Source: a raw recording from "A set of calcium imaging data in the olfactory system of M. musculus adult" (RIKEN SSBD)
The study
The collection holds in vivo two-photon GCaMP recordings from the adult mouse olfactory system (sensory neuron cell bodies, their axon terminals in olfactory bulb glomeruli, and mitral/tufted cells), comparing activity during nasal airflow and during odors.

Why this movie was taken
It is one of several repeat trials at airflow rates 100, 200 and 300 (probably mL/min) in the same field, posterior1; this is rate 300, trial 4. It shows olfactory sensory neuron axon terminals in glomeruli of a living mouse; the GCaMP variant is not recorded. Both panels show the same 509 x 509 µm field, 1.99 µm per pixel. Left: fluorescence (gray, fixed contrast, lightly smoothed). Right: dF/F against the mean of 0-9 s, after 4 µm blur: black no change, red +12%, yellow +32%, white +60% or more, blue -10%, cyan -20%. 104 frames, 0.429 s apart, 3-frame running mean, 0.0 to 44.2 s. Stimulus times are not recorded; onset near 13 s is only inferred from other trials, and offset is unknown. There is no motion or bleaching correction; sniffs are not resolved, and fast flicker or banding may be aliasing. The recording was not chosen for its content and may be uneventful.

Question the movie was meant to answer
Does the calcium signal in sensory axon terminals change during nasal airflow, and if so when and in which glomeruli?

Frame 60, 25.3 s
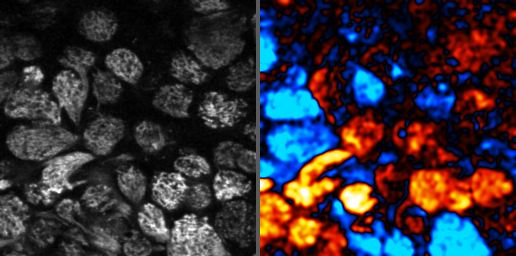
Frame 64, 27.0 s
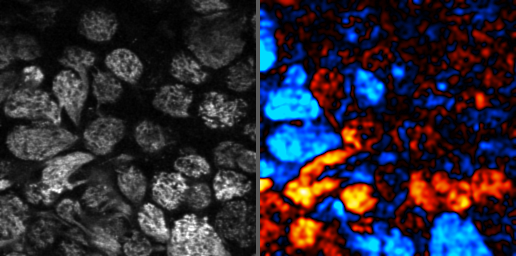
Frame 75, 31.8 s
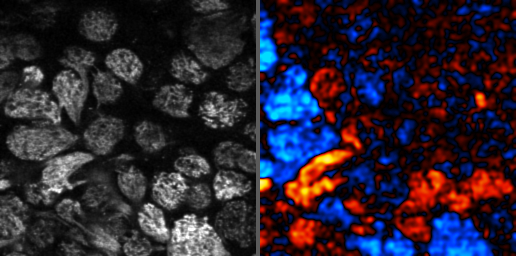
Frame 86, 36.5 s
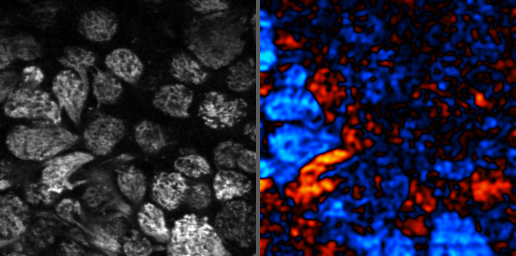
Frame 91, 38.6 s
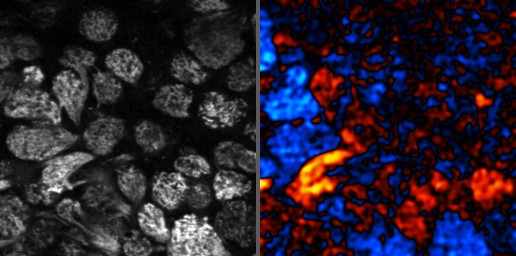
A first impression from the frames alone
One part of a glomerulus empties after the drive while adjacent bands stay active and strengthen late. Seen: at 24.9-28.8 s the lower-left knot is among the strongest parts. By 37.8-44.2 s it has faded to weak signal, while two bands joined in a C around a dim core remain strong and rise from about 23% to 30% at 36.5-38.6 s. So this is not only incomplete decay: the pattern redistributes. Established: axons in one glomerulus mostly share a receptor, so sustained internal differences are not expected. Inference: two axon populations or two glomeruli may overlap in depth, one following the drive and one holding a long after-response. A slow, repeatable focus change at a bright border is the main rival. The notes report the bands but not the opposite course of the knot.

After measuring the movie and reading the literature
Two touching glomeruli, one with a long after-response
What looked like one cluster of nerve endings emptying at one end is more likely two touching clusters: in all four strong-airflow trials the small one mostly fades while the large one keeps about a third to a half of its response, and the apparent late strengthening does not repeat.

No receptor label, calcium-insensitive channel or z-stack accompanies these recordings, so the tests that would identify the compartments cannot be run. All trials show one structure in one field.

Sensory axons in one glomerulus normally share a receptor (established knowledge), so one end emptying while the sides stay active would be unusual. The opposite courses are real: in 4 of 4 rate-300 trials the lower-left knot mostly decays while the bands hold. On unclipped pixels the late/drive ratio is -0.01 to 0.17 in the knot, 0.40 to 0.50 in the upper band and 0.24 to 0.49 in the lower band.

The more likely reading is two touching glomeruli. Clusters learned on three trials are compact and separate in the held-out main movie. The main-movie ratio map prefers two components, and the ratio steps up close to a dip in resting brightness in all four trials. Cluster separation is moderate (silhouette 0.33), and a similar dip lies inside the knot. The knot tracks a separate neighbouring glomerulus better than the band in only 3 of 4 trials. One glomerulus with two axon types therefore stays possible; such glomeruli are about 5% in mice with OMP.

Two parts of the first reading fail. The late strengthening appears in 1 of 4 rate-300 trials, where core and right knot step up too. The C around a dim core mostly reflects a bright resting core; in absolute change most of the elongated glomerulus persists. A mixture with suppressed signal fits the core, but that is correlation.

Focus is the main artefact. Between-trial baseline differences do raise bands and lower the knot. Measured on surrounding glomeruli, drift predicts at most about 2 points in the main movie and trial 2, and about 7 to 8 in trials 1 and 3, against 43 to 51 in the upper band. A synthetic drift was recovered. At rate 200, however, focus may explain about 18 of 24-30 points, so that movie is weak support. Local axial movement is untested. Lateral shift is too small. Clipping exaggerated the lower band but does not create the split.

At rate 100 both parts respond briefly, the knot more strongly, and no clear plateau follows.

The source paper could not be read. Functional clusters inside glomeruli are known; what is left is an after-response difference between touching compartments, seen once. The cause of the plateau is unknown.

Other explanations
1. One glomerulus co-innervated by two axon types, about 10%. For: they touch, with intermediate ratios near the border. Against: compact border and a brightness dip; mixed glomeruli are about 5% in OMP+/- and OMP+/+ mice. Genotype here unknown.
2. Focus change as main cause of the plateau, about 9%. For: baseline differences between trials raise bands and lower the knot (trial 1 to main, +24 and -8.5%), and the trial-1 late map resembles that difference, r 0.78. Inside the body, trials 1 and 3 fit the main-movie template with coefficients 1.18 and 1.05, and trial 3's late frames elsewhere match the main baseline slightly better than their own (0.976 against 0.970). Against: on surrounding glomeruli the coefficients are only 0.30 and 0.45, predicting about +7 to 8 points in the upper band, against 51 and 45 measured. In the main movie and trial 2 rate-300 and rate-200 templates predict -1.9 to +0.6 and the rate-100 template at most +1.7. A synthetic 50% drift was recovered at 0.53-0.54. At rate 200 focus could explain about 18 of 24-30 points. Drift local to this glomerulus or along an unsampled direction is untested.
3. Lateral shift as main cause, about 1%: the 0.1-0.3 px drift predicts +2.6% upper and -2.5% lower; 1.5 px gives at most 12 and 5.5%, against 43 and 33% in the main movie.
4. Processing, about 2%: clipping inflates lower-band ratios but the split survives on unclipped pixels. The 3-frame mean (about 1.3 s) cannot make a difference lasting over 15 s (inference). Unknown detector offset changes percentages; it cannot make one region decay and another hold (inference).

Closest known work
Nearest opened: PMC6265328 (passages). Same: contiguous pixel clusters with different sensory-terminal responses, there explained by co-innervation; about 4.8% of glomeruli in OMP+/- and in OMP+/+ GCaMP3 mice, 24.7% in OMP-/-. Differs: clusters defined by odor tuning. Left as new here: a difference in after-response to airflow between touching compartments, in one field.
PMC8270923 (passages): region-specific calcium fluctuations in tadpole glomeruli, attributed to axon subgroups. Differs in species and stimulus.
PMC13116878 (passages): cites airflow responses in about half of glomeruli with glomerulus-specific amplitude; the passages read describe no such after-response.
PMC4585128 (not opened, abstract only): habituation after long odor stimulation; a different effect.

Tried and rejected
Lateral shift: too small. Focus change: small on surrounding glomeruli in the main movie and trial 2, several points in trials 1 and 3, possibly most of the plateau at rate 200. Clipping: lowers lower-band ratios to 0.24-0.49 at rate 300 but leaves the split. Late rise: not repeatable. My earlier statements corrected: at rate 100 the elongated body is not silent, as its upper band peaks at +17% and whole body at +10% around 14-16 s, against +19 and +33% in the knot, so that trial shows a difference of degree only; and there is a resting-brightness dip near the border. Literature searches found no report of this exact pattern. The dF/F colour panel was not decoded numerically.

